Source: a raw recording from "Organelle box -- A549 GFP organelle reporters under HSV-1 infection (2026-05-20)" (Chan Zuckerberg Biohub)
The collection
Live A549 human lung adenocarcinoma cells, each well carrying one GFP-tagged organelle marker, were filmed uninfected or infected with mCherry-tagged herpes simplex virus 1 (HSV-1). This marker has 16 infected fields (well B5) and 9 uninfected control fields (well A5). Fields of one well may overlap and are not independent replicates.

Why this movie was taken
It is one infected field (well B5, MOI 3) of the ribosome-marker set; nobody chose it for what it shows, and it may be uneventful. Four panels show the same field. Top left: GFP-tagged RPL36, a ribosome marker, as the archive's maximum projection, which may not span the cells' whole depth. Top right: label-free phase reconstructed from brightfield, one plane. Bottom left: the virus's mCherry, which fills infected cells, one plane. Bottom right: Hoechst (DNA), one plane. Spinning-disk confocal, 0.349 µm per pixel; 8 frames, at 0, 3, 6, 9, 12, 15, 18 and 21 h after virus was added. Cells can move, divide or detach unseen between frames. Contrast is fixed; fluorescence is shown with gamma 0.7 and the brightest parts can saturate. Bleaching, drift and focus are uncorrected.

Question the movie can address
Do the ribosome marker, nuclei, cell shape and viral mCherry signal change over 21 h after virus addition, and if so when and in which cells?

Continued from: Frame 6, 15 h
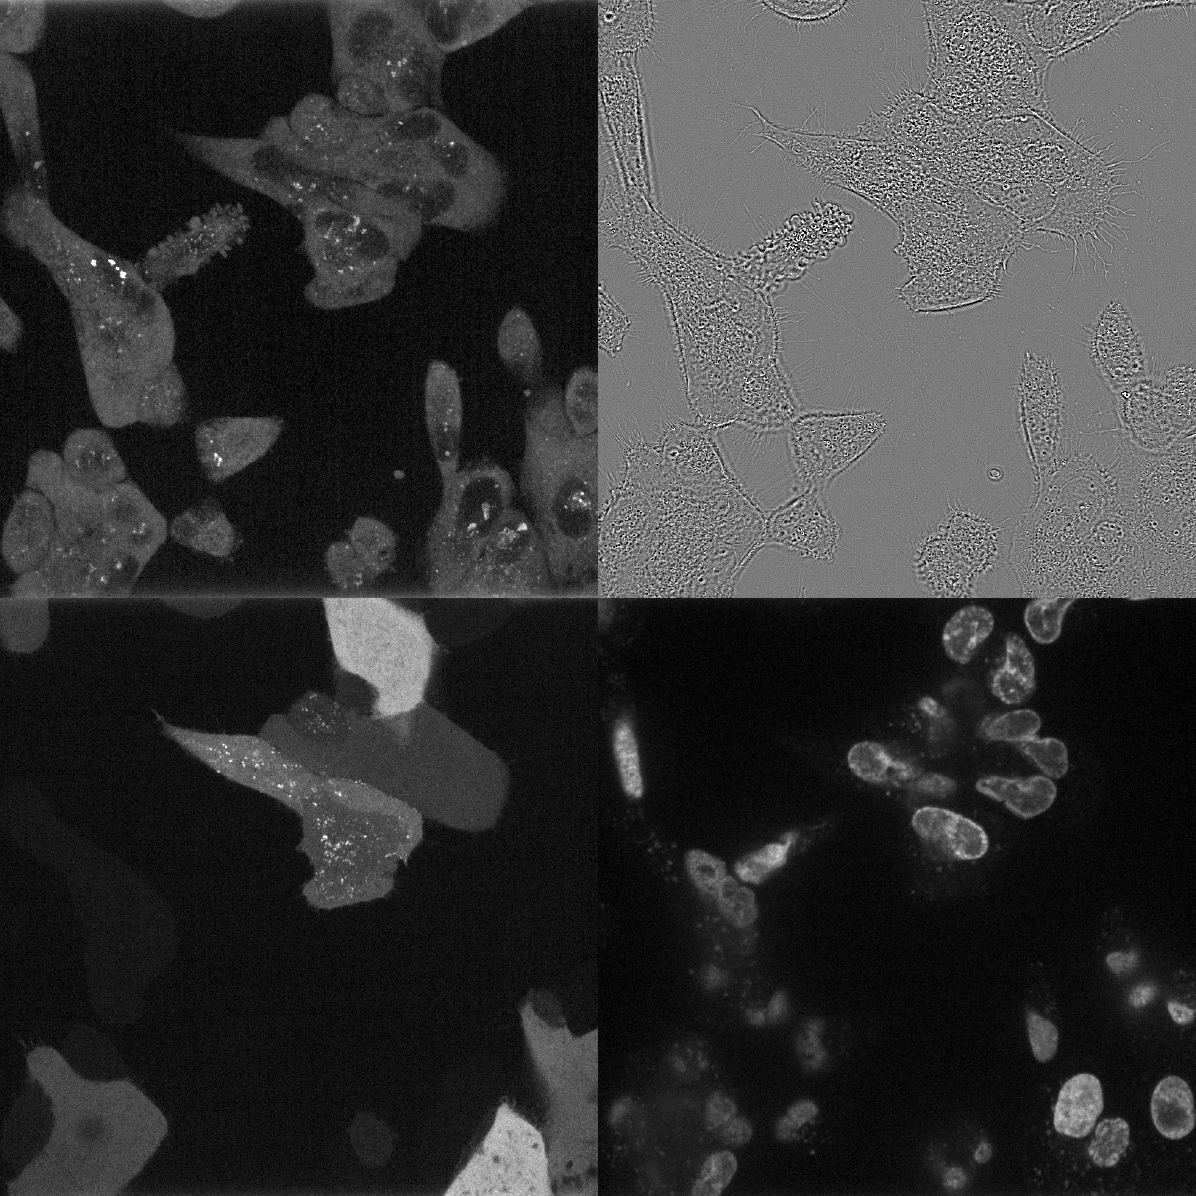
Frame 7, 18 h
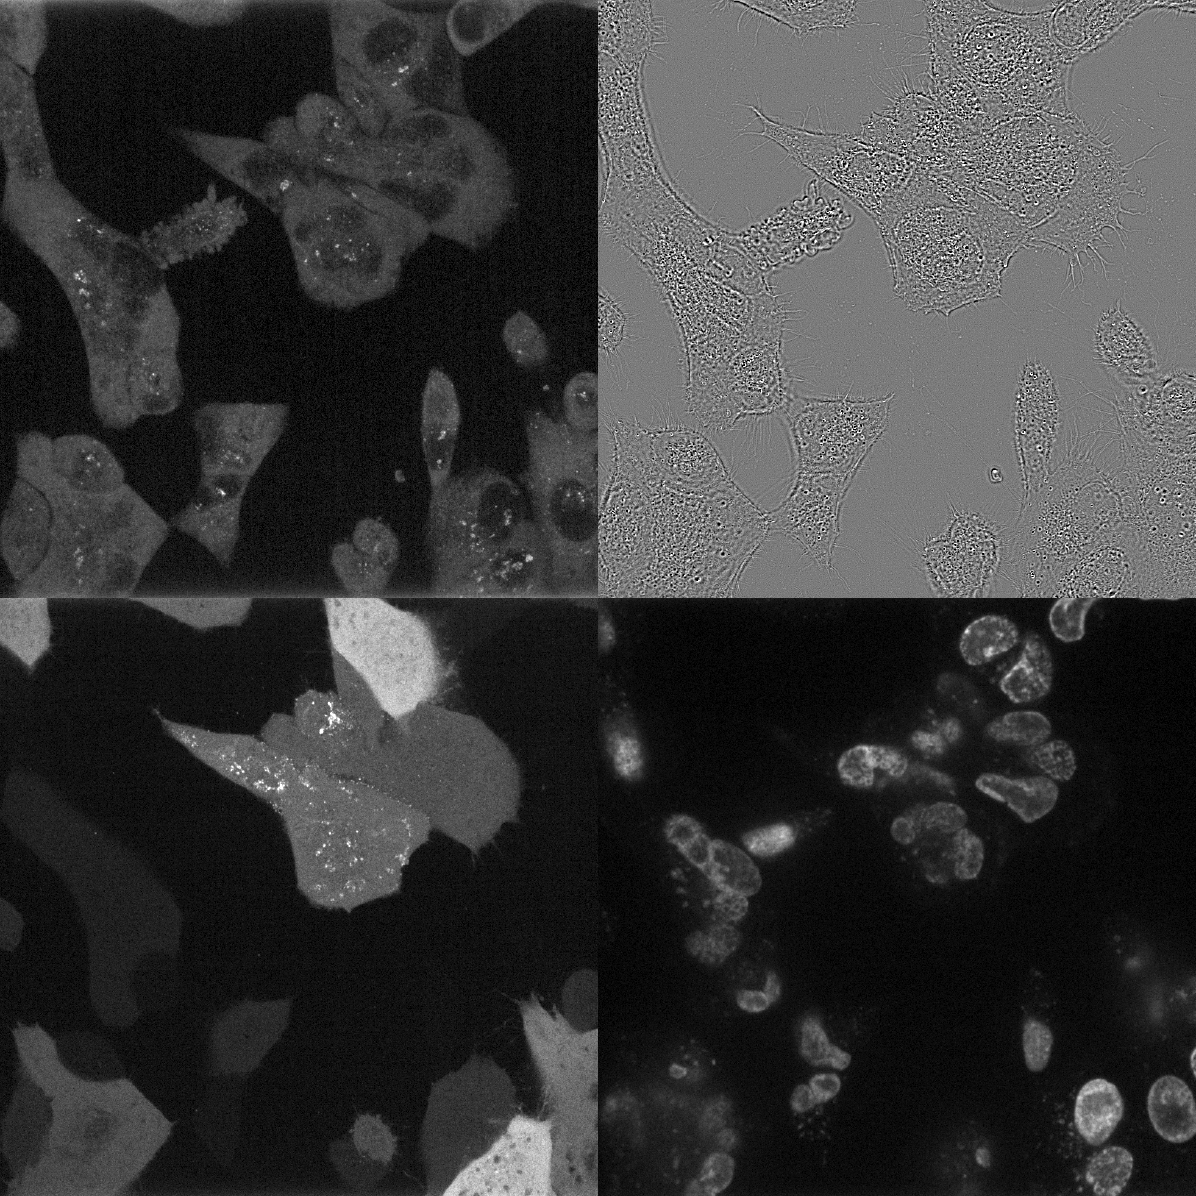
Infection is now reaching the cells that lagged, and expression is evening out within part of the upper cluster. Between 15 and 18 h the two lower central cells and the lower-right neighbour gain mCherry, and small lower cells brighten. The intensity step between the elongated and lowest cells, about 1.6-fold at 15 h, has disappeared. Cytoplasmic mixing through cell fusion would do this, and the even, multinucleate bodies elsewhere in the field favour it; the lowest cell catching up remains possible, because membranes are not labelled. Puncta have enlarged beside one upper nucleus and line the border with the broad cell, perhaps reflecting viral or vesicle traffic toward contacts.

The lowest cell's oval nucleus now appears multilobed with pale interiors or joined by others, which fusion would also explain. Several nuclei crowd the left-hand body, some with rims, although mCherry there remains faint. RPL36 leaves larger dark nuclear areas on the left, and lower-right nucleolar clumps look smaller and more scattered, so the resistance noted at 15 h is weakening, though focus may contribute.

Contraction is not one-way: the lower central pair has respread and touches. The left-hand cell still blebs, attached and without detectable mCherry.

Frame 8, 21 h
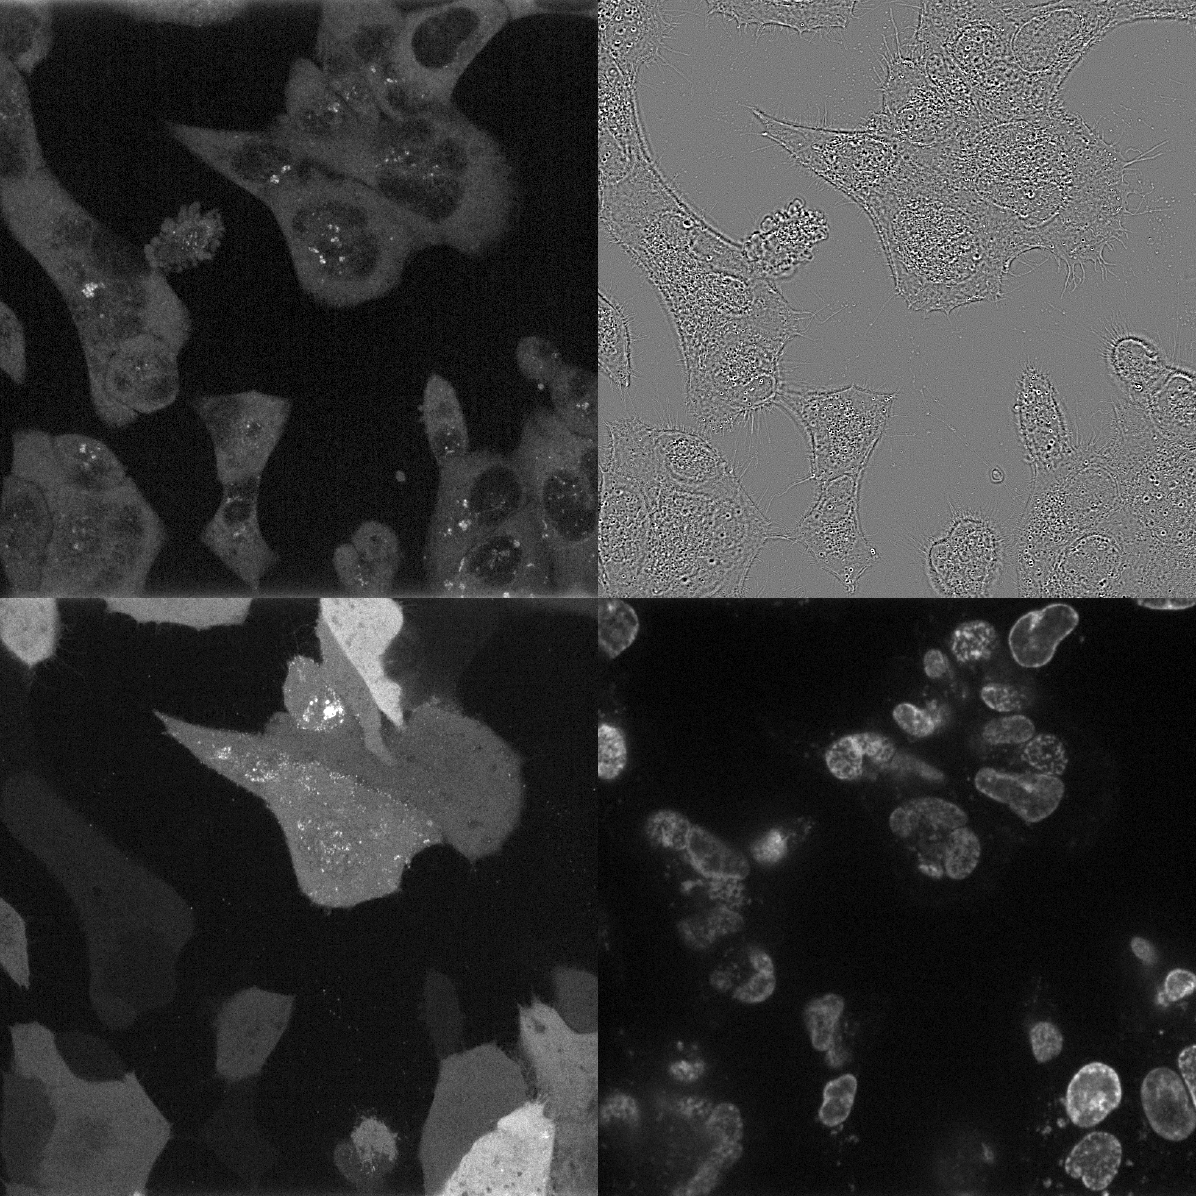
Lagging cells are still accumulating viral reporter at 21 h, with no visible cell lysis. The upper cell of the lower central pair and the lower-right neighbour roughly double in mCherry, the left-edge cell brightens, and the slender lower-right cell becomes faintly positive, while the broad upper cell has levelled off. The left-hand multinucleate body remains faint, so infection stays asynchronous.

In the upper cluster, the brightest cell narrows and loses its broad right flank while neighbours extend beside it. mCherry puncta enlarge around the small upper cell's nucleus but become finer and more scattered in the elongated and lowest cells. Those two still show no clear border step, and the broad cell holds at least three rimmed nuclei within one evenly filled outline. Fusion is the best reading, since separate cells lay there at 6 h.

RPL36 has largely lost its nucleolar clumps in the lower-right nuclei, leaving dark interiors; nucleolar disruption seems delayed there, not resisted. Cytoplasmic RPL36 persists but is now about 40% below its starting level, while uninfected controls hold theirs, so bleaching is an unlikely cause. The ribosome pool is probably shrinking, as in other work where HSV-1 depletes ribosomal subunits and draws biogenesis factors out of nucleoli (PMC12204162), although the tag reports RPL36 rather than whole ribosomes.

The blebbing cell rounds further without detectable mCherry, making death more likely again but leaving its cause unresolved.

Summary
A549 cells assemble RPL36 into pre-60S ribosomal particles in nucleoli and export them to the cytoplasm. HSV-1 uses the resulting ribosomes while, in other work, it remodels the nucleus. At 0 and 3 h the cells formed a spread sheet with large RPL36-rich nucleoli and no detectable mCherry. Between 3 and 6 h the sheet contracted and opened gaps, with nucleoli little changed and mCherry just detectable in one cell. By 9 h five cells expressed mCherry, and chromatin in some formed rims around Hoechst-poor interiors, probably viral replication compartments. Between 9 and 12 h the sheet broke into islands, many nuclei lost their large RPL36-rich nucleoli, and neighbours on the left and in the upper cluster probably fused into multinucleate bodies. Expression reached more cells through 15–21 h, and rimmed or mottled chromatin became common. Some lower-right cells kept nucleolar RPL36 at 15 h, though it was largely gone by 21 h. Cytoplasmic RPL36 persisted but fell by about 40%, so the ribosome pool probably shrank. Most surviving cells stayed attached and some respread; lysis was not seen.

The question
Yes: all four features changed, in an overlapping sequence. Cell shape changed first, by 6 h and across the sheet; cell cover fell from nearly complete to about 0.89 at 6 h, 0.72 at 9 h and 0.56 at 12 h, then levelled. mCherry was barely detectable in one cell at 6 h, clear at 9 h in two upper cells and faint in three others, including lower-left and lower-right cells, and present in most remaining cells by 21 h. Chromatin margination began by 9 h in mCherry-positive cells and was clear across the upper cluster at 15 h. The largest nucleolar RPL36 region per nucleus fell from about 60 µm² at 3–6 h to 45 at 9 h, 18 at 12 h and 10 at 21 h, including in cells without clear mCherry; lower-right cells were late. In three uninfected control fields the sheet filled in, no mCherry or chromatin rims developed, and nucleolar and cytoplasmic RPL36 held; two other infected fields contracted and lost RPL36 as here. The changes therefore go with the infected well rather than with imaging or bleaching, but there is one well per condition, and focus and unseen movement limit cell-by-cell timing.

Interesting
1. Contraction precedes clear mCherry by about 3 h and includes cells that stay dim. Control fields spread over the same hours, which argues against light stress; early viral effects, signals from infected neighbours or a difference between wells remain. In other work HSV-1-infected cells round up, faster when a viral complex that stabilises focal adhesions is missing (PMC5215335). Compare replicate wells, UV-inactivated virus and an immediate-early protein stain.

2. mCherry puncta mark the elongated cell and its neighbours, whereas the brightest upper and lower-right cells look mostly smooth, so puncta do not simply follow reporter level. At 12 h, puncta lie over the lowest cell while most of its cytoplasm is dim and a bright strip, probably the oval cell of 9 h, shows along its lower edge. They could be transferred particles or vesicles, or an overlapping process of a neighbour. I am moderately sure of the pattern, not its identity. Test with capsid and endosome markers, in z-stacks.

3. Neighbours seem to merge. Left-hand cells bordered at 9 h become one body by 12 h, which then fills with mCherry at one even level around several nuclei; the broad upper cell does the same, and the elongated and lowest cells lose their mCherry step between 15 and 18 h. Fusion is the best reading, although some lobed nuclei were present at the start. Wild-type HSV-1 plaques are usually not syncytial, while some viral mutants are (PMC10535440), so the strain matters. Test with membrane labelling, faster imaging and mixed cells carrying two dyes.

